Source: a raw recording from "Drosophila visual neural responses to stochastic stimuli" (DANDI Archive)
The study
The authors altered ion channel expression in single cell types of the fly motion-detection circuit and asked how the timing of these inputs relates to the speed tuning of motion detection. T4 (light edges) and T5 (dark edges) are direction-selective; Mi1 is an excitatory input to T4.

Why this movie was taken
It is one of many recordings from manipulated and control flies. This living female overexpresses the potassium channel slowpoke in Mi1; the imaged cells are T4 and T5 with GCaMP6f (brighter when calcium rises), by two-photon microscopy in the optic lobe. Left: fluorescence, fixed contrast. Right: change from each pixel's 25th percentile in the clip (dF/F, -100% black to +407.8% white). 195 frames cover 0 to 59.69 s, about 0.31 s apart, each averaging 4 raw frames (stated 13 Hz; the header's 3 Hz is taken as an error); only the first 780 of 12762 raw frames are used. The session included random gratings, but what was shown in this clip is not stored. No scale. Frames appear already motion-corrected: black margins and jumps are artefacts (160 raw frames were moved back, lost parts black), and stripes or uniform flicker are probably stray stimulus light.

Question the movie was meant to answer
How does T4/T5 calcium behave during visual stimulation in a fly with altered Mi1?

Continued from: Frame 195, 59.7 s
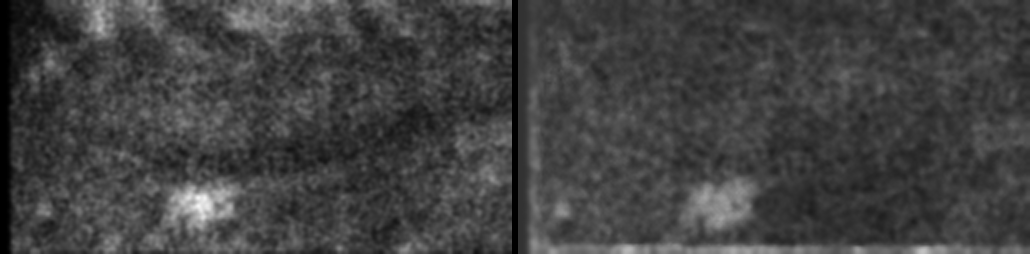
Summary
T4 and T5 neurons compare differently timed inputs from neighbouring points in the visual field, and other work shows that their axons carry direction signals into a retinotopic lobula plate, one layer per preferred direction [PMC5582866]. The imaged bands are probably those terminals. After weak early signals, the terminals were quiet until about 8.5 s, when scattered groups responded. Four travelling sequences followed, each crossing the imaged neuropil in roughly 2 to 3 s: two one way (about 11.0–13.7 and 23.1–25.9 s) and two the opposite way (32.2–34.8 and 44.6–47.1 s). Each site usually rose and cleared within about 0.6 s, as expected if moving edges recruited neighbouring axons in turn. Between sequences some groups stayed in place, notably one cluster raised from 35.4 to about 43 s. After a local response at 48.0–50.8 s the terminals were nearly silent by 57.2 s, then one group climbed in place, strongest at 59.1–59.4 s, while the rest of the neuropil rose weakly. Registration gaps and tissue shifts, especially near 45 s, limit some readings.

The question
The movie answers this partly. T4/T5 terminals in this fly produce strong, brief, local calcium responses in ordered sequences, separated by calm (2.5–8, 31.4, 52–57 s). In other recordings of the dataset (two more flies with slowpoke in Mi1, one Mi1-driver control and one CT1-driver control) the same four sequences appear at nearly the same times and in the same senses. They are therefore almost certainly driven by a common stimulus, although its type, direction and speed are not stored. Extra slowpoke in Mi1 does not silence the imaged population or abolish orderly recruitment. The last two sequences come about 1 s earlier here than in the others, but the other slowpoke flies resemble the controls, so a different imaged visual position is a likelier cause. T4 may still be impaired, because both cell types carry GCaMP6f and T5, which does not rely on Mi1, could account for much of the response. With so few flies and no range of speeds, nothing can be said about altered speed tuning.

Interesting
1. The band below the strip carried sequences both ways. The opposed travel is clear, its cause uncertain: differently tuned axons may intermingle in this plane, or terminals may also answer the opposite direction. Test single edges in known directions, with T4 and T5 labelled separately.

2. One cluster stayed raised for about 8 s (35.4–43 s), while most sites cleared in under a second; the same site or its neighbours were also active at 17–20 and 58–60 s. This could reflect tonic input, repeated calcium entry or slow clearance. I am moderately sure it is calcium, since the landmarks held. Test with faster imaging, a calcium-insensitive reference label, and darkness versus static patterns.

3. The upper band's share changed between sequences. It was nearly as strong as the lower band at 11–14 s but about a third as strong at 23–26 s, although both ran the same way, so direction preference alone does not explain it. Edge polarity might: the whole field is faintly lifted between the first and second sequences, and again between the third and fourth, as if a light edge left the screen bright and a dark edge cleared it. If so, T4 led some sequences and T5 others. My confidence is low, because the lift could be diffuse calcium. Test with light and dark edges of known timing in control and slowpoke flies.

